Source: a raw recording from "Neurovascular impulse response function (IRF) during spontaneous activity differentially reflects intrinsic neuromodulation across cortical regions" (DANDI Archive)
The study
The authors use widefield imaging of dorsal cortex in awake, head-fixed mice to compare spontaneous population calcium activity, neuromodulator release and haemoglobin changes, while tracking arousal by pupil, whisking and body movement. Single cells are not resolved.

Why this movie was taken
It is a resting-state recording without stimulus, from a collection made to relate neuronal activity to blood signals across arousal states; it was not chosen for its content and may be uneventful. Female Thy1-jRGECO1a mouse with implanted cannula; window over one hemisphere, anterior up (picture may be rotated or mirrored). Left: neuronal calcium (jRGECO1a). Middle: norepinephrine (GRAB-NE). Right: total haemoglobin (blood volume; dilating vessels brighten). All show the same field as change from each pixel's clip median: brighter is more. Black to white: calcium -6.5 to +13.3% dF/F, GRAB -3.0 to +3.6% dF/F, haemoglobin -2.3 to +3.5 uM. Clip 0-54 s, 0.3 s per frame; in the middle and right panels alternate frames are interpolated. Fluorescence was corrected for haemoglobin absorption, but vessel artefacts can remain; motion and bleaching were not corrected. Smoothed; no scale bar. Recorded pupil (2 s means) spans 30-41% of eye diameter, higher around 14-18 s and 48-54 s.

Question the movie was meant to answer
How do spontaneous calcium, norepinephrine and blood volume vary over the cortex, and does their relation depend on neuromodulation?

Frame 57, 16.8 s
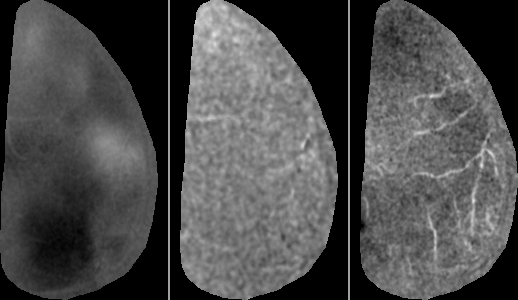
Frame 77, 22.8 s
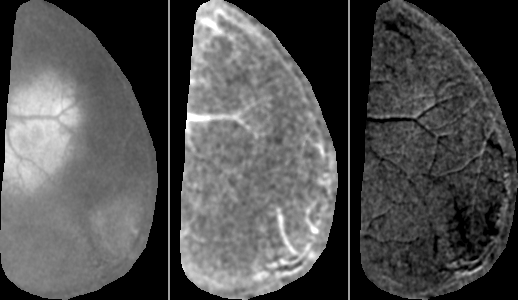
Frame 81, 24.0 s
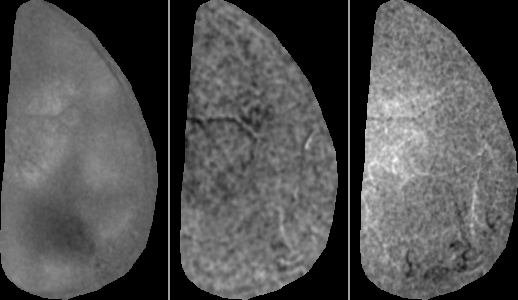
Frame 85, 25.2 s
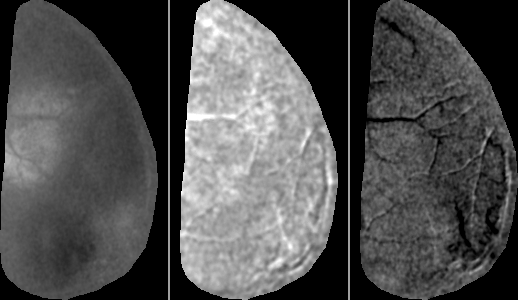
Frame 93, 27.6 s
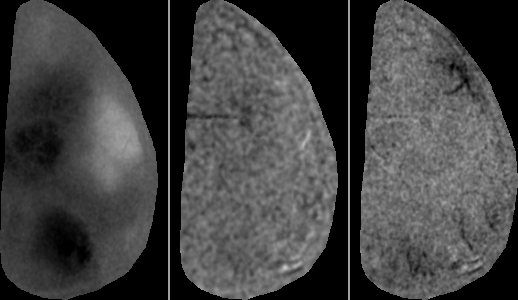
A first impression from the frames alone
Neuronal silence is repeatedly followed by a local fall in blood volume. Posterior calcium troughs at 16.8, 26.1 and 44.7 s are each followed about 1.5 s later by low posterior haemoglobin (18.3, 27.6, 46.2 s) while other cortex is closer to median. The blood map at 33.9-34.2 s likewise spares a central patch, matching the quiet medial and posterior areas around 33.0 s. Coupling may therefore work downward as well as upward, so pauses below ongoing firing could withdraw vasodilator drive (inference). The overlap is approximate; at 46.2 s the low zone is more posteromedial than the trough.

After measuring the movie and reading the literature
Local dips in cortical activity lower blood volume
In five recordings from three awake mice, blood volume in a patch of cortex tended to run low one to a few seconds after the patch became less active than its own median, as ordinary two-way coupling between neurons and blood vessels would predict; the cause was not tested.

First, what could not be settled. The mouse moved too often for a strictly movement-free test of these troughs. Troughs with no preceding local peak, the cleanest test against washout of an earlier dilation, show significantly low blood volume in 3 of 5 movies, not in this one or the blockade movie, and a significant fall from the pre-trough level in only 1 of 5. Without a global term, downward gain is reliable in 1 of 5.

The observation itself is real. After the posterior calcium troughs at 16.8, 26.1 and 44.7 s, haemoglobin in the patch drops to -1.32, -0.80 and -0.78 uM, against -0.69, -0.32 and -0.57 elsewhere. The third is an absolute dip at 45.6 s and only relative at the named 46.2 s. Of 13 deep posterior troughs, 13 are followed by blood volume below the rest of cortex and 10 by a fall from just before. The map at 33.9-34.2 s resembles the calcium map at 33.0 s; the maps after 26.1 and 44.7 s are borderline.

Lagged local coupling repeats in 5 of 5 movies from three mice: 1.2 s in four, 2.4 s under noradrenergic blockade.

Does it work downward? Removing the hemispheric mean could fake this, because a rise elsewhere becomes a fall here. I simulated upward-only coupling: it gives a down/up ratio of 0.17-0.43. The observed ratio exceeds that limit in 4 of 5 movies, but only just fails to in the main movie (0.74 against 0.76). I then split each tile's raw calcium at its median and entered global signals only as covariates. Downward gain is positive in 5 of 5, intervals above zero, at 0.17-0.32 uM per % dF/F, close to the upward 0.16-0.31. Past activity is in that model, so a linear washout is accounted for.

The data processing limits this. Clip-median subtraction means that 'quiet' is relative; silence is not shown. Smoothing and interpolation set the timing to about 0.6 s but cannot make a lagged local match that shift and permutation nulls lack. Absorption leaking into calcium should act at zero lag, where correlation is near zero in 4 of 5.

The best reading is ordinary near-linear coupling, with a falling half, plus some undershoot after earlier peaks in the named events. The dataset's abstract fits such an impulse response, and the nearest opened paper, PMC5648115, reports delays of 0.65-0.86 s. What is left is a separate downward estimate. Vasodilator withdrawal is a guess: no vessel tone or mediator was measured. The source paper could not be read.

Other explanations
1. Washout or undershoot after an earlier peak or movement. For: two named dips follow movement-related Hb peaks; for isolated troughs, low Hb beats the null in 3 of 5 movies (not main, not blockade) and a fall from the pre-trough level does so in 1 of 5. Against: downward gain stays positive with past peaks in the model, 5 of 5. Very likely enlarges the named dips; as sole cause 0.09.
2. Local dip created by removing the hemispheric mean (upward-only coupling). For: can produce part of the effect, and the mean-removed fit of the main movie does not exclude it. Against: the covariate model without mean removal, 5 of 5; three absolute dips. 0.05.
3. Haemoglobin absorption left in calcium. For: zero-lag r is 0.19 in the blockade movie. Against: zero-lag r is -0.04 to 0.05 in 4 of 5 and Hb lags. 0.02.
4. Norepinephrine vasoconstriction. Against: no local GRAB rise at troughs (inspected, not tested); coupling present under blockade, one movie. 0.01.
5. Edge, motion or vessel artefact. Against: survives 10-20 px erosion and tile medians. Motion itself was not corrected. 0.01.

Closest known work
Nearest opened: PMC5648115 (passages): Thy1-GCaMP6 wide-field plus haemoglobin; HbO2 lags evoked GCaMP by about 0.65 s, and it cites about 0.86 s for spontaneous GCaMP-HbT. Same: lagged coupling of spontaneous signals, sign-symmetric in a correlation. Different: troughs not separated; the delay data were anaesthetised. Left as new: only the separate estimate of downward gain in awake mice, a check on a linear model.
PMC6284571 (in full): spontaneous calcium patterns convert into similar haemodynamic patterns, less faithfully when activity is weak; about coactivations, not troughs.
PMC10592480 (passages): says that resting haemodynamics in awake mice are largely predicted by excitatory calcium. PMC5206542, likely the primary source, was not available.
PMC4922613 (passages): local neural plus global arousal-linked haemodynamics; stimulus-driven.
PMC4748280 (passages): evoked blood-flow decrease with partly decreased neuronal activity, cat.
PMC12342811 (passages): human BOLD deactivation with decreased spiking; evoked.
PMC11177117 (passages): imaging method only.

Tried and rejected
Raw signals with no global term: downward gain reliable in 1 of 5 movies (blockade).
A special or stronger downward mechanism: not supported. Down is not reliably larger than up in any movie. After mean removal, split gains do not clearly improve held-out fit (at most 0.185 vs 0.184, blockade); on raw data the split does better in main (0.209 vs 0.183) and blockade (0.326 vs 0.312), the main gain with a negative down coefficient, unexplained.
Claim that isolated troughs rule out washout: withdrawn after a check.
Haemoglobin before the trough as a control: -0.00 to +0.07 uM, vs -0.12 to -0.24 after.
Source paper, PMC5206542 and PMC4988587: not available.

